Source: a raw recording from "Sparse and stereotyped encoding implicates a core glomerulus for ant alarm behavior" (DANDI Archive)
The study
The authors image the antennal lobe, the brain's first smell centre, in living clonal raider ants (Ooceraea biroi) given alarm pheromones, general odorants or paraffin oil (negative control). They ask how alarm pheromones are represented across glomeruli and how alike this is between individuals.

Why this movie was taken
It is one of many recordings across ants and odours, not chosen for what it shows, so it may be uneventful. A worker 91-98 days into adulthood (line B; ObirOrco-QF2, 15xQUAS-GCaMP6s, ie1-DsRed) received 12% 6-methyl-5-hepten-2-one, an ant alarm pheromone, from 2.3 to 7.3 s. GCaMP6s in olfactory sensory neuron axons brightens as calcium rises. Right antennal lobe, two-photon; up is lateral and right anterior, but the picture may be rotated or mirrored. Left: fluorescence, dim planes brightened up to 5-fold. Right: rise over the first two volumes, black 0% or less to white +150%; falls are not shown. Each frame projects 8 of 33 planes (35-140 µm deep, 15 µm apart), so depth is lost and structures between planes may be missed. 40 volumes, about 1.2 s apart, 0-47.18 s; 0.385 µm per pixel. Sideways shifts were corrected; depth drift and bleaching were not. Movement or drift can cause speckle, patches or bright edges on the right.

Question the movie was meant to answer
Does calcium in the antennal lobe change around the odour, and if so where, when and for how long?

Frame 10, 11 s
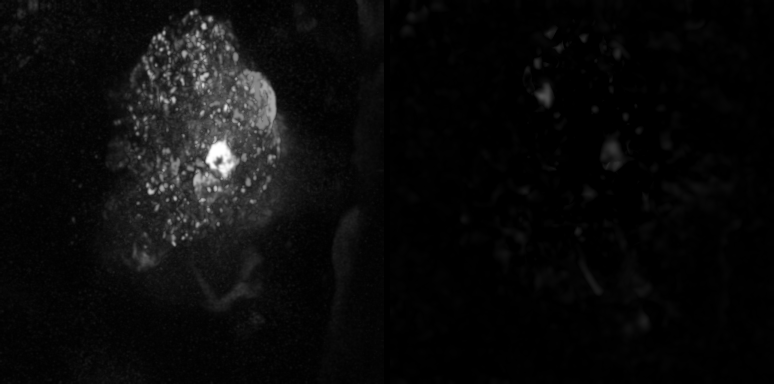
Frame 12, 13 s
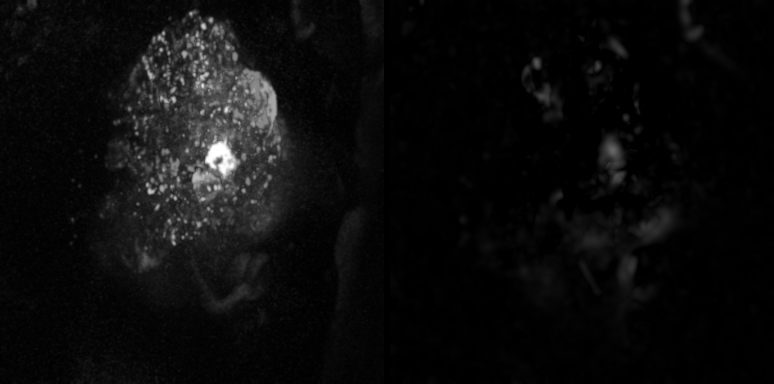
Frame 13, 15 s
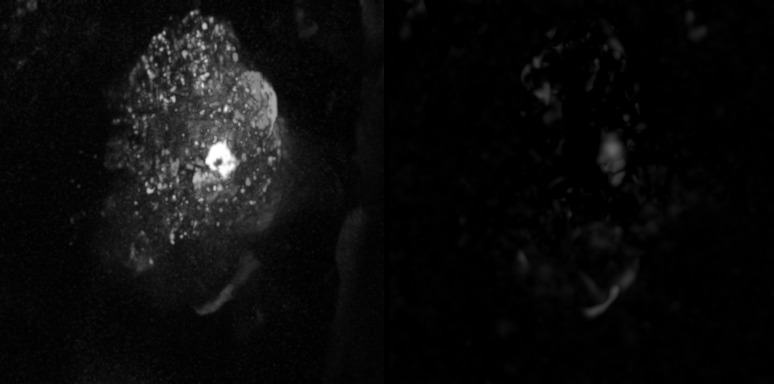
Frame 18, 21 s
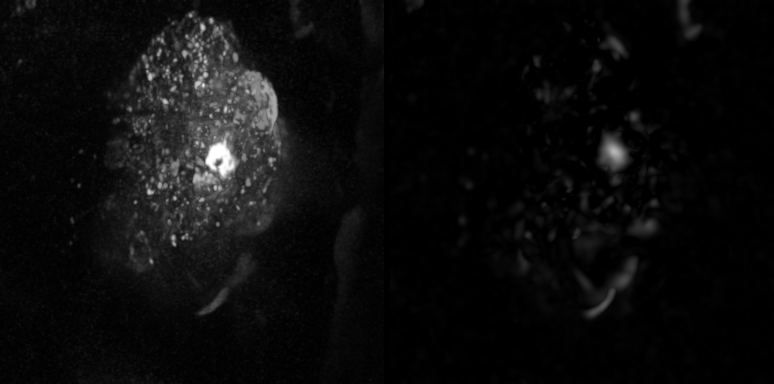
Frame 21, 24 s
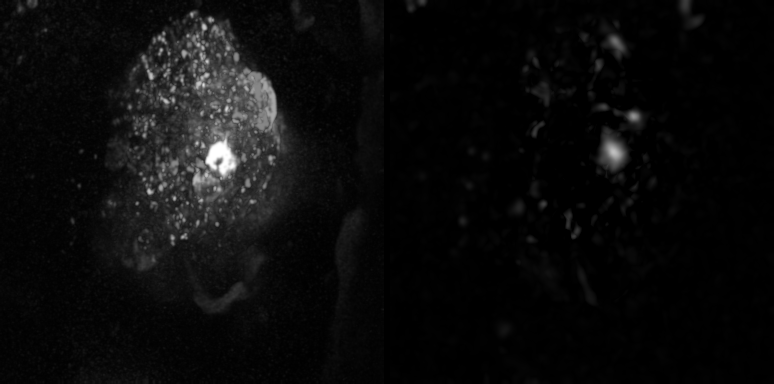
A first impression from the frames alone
One glomerulus rises only after the odour and stays raised to the end. Seen: the OSN terminals here show no rise during the odour. A patch appears at about 10 s, fills by 11-13 s and is still there at 47 s, and the notes measured total fluorescence at least a fifth above rest while the lobe dimmed. Known: GCaMP6s decay alone is too fast to hold a signal this long. Inference: late odour arrival or slow clearance at its sensilla, tonic firing, an OFF (post-inhibitory) response, or calcium-store release. A late onset and an absent decay may need separate explanations. Lasting local depth drift is the main non-biological alternative.

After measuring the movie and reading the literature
One smell unit lights late and stays lit
After a five-second puff of one ant alarm odour, a single smell-processing unit in the ant's brain brightens several seconds late and is still brighter than its surroundings about 40 seconds after the puff ends, in all four recordings examined from probably two ants.

Untested first: there is no oil trial, calcium-insensitive marker, odour measurement or full depth stack, and the source paper could not be opened. What follows is a shown rise with an inferred cause.

The first reader's observation is right. A bright, ring-like glomerulus deep in the lobe does nothing measurable during the nominal odour window. It brightens from 8.5-10 s and is still bright at 47 s. Raw fluorescence is within 3% of rest until frame 8, reaches 1.17 by frame 13 and stays near 1.15 while the lobe fades.

Focus is the obvious worry, because the neighbouring bulb dims as this one brightens. I paired late frames with the early frames whose surroundings matched best. The glomerulus was 1.17 times brighter, the lobe 0.94, and none of 149 control boxes reached it. The same test is positive in all four trials with this odour: 1.17 and 1.21 in this ant, 1.42 and 1.14 under another subject id. That the two ants' glomeruli are the same one is inferred from position.

Persistence is a little weaker than the rise. In the last ten frames the glomerulus exceeds every control box in four of four trials, but its own starting brightness in only three; in the fourth it is at 0.98 with the lobe at 0.77.

One measurement goes against a tidy story. With 4-methyl-3-hexanol in the same ant this glomerulus does not rise. It falls to 0.72, below all 144 control boxes, after starting brighter relative to the lobe. Inhibition, decay of earlier activity or movement could explain that, so odour selectivity is only suggested.

'Only after the odour' means less than it sounds. The earliest responses in any movie appear at about 3.6 s and the strong hexanol response at 6-7 s. The group's follow-up uses volumes 1-5 as baseline and 9-14 as peak. This glomerulus starts after nominal offset in three of four trials and at 6.0 s in the other, so an OFF response is unlikely. It is still slow: another spot in this movie starts at 3.6-4.8 s and fades.

The plateau's cause is unknown. Odour may linger, or receptors may switch off slowly. Flies show prolonged sensory-axon calcium after odour and receptor-specific firing for minutes after a half-second pulse. The nearest paper opened, from the same group, reports slower decline of 3-hexanone responses in one alarm glomerulus of old ants. What is left as new is the late start and plateau for this odour, which the unopened source paper may already plot. The maximum projection of eight planes limits amplitude and shape but does not by itself explain four repeats.

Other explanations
1. Depth drift or movement, about 8%.
For: speckle, neighbour dimming, right-panel swings, unexplained fall in the hexanol movie.
Against: 0 of 124-152 control boxes match it after depth matching in 4 of 4 trials. Puncta matching tests the surroundings, not this exact depth.

2. OFF or post-inhibitory rebound, about 8%.
For: starts after nominal offset in 3 of 4 trials.
Against: 6.0 s in one; onsets scatter over 5 s; no clear preceding dip in the main movie.

3. Lingering odour at tube, parafilm or sensillum (one form of the favoured explanation).
For: unmeasured stimulus; antennae fixed about 1 mm from the tube, odour through a vial and manifold.
Against as sole cause: another spot in the same movie fades.

4. Slow receptor deactivation with tonic firing (the other form).
For: one-glomerulus plateau.
Against: no electrophysiology.

5. Calcium-store release or failed axonal clearance, about 5%. Not tested. Weakly against: another glomerulus in this ant returns to 8% of a larger peak by 45 s with hexanol.

6. Slow spontaneous or carry-over activity, about 4%.
For: variable resting level and the slow fall in the hexanol movie.
Against: a rise in 4 of 4 trials with this odour.

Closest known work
Nearest: PMC11265976, passages opened. Same: species, line, OSN-axon GCaMP6s, similar rig and trial length, slow-declining responses (PGb to 3-hexanone in old ants). Different: odours, and no one-glomerulus plateau to 6-methyl-5-hepten-2-one in the passages read. Left as new: late start and plateau in one glomerulus for this odour.

PMC5960692, passages opened. Same: OSN-axon calcium in fly glomeruli classed as on, off or prolonged beyond the odour. Different: fly, 10 s pulses; no plateau of 35 s or more in the passages read.

PMC4735300, passages opened. Same: receptor- and odour-specific tonic firing outlasting a brief pulse (0.5 s of methyl propionate, about 220 s). Different: fly Or42b, electrophysiology.

PMC6581506, passages opened. Same: OSN-terminal calcium hardly adapts. Different: odour stays on for 2 min.

PMC4177743, not opened (abstract). SNMP1 needed for rapid pheromone activation and termination in Drosophila; a candidate mechanism, not tested here.

PMC2841603, not opened (listing). Earlier ant antennal-lobe imaging.

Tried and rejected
- Drift as the whole cause: rejected by depth-matched pairs against control boxes.
- Right-panel amplitude: rejected; it swings about 3-fold with movement and is contaminated by a frame-3 jump in the second same-ant trial.
- Treating that movie as uninformative: rejected; re-baselining to frames 3-7 recovers a rise from 9.7 s.
- Automatic onset for the 3-hexanone ring (23 s): ignored, as its baseline window already contains the response.
- Late right-panel growth in one trial of the other ant: not used, because match quality falls to about 0.6 and raw signal falls below its start.
- A firm odour-selectivity claim: dropped after a check, since the hexanol movie shows an unexplained fall, not a flat trace.
- 'No response before 4 s': corrected to about 3.6 s.
- Artefact of processing: the left panel is a maximum over 8 depth planes, with dim planes brightened, so it can mix depths and hide dimmer structures. It cannot give the site an odour-timed rise in 4 of 4 trials without motion or signal change, but it limits amplitude and shape. No frame averaging or excerpting: all 40 volumes were used.

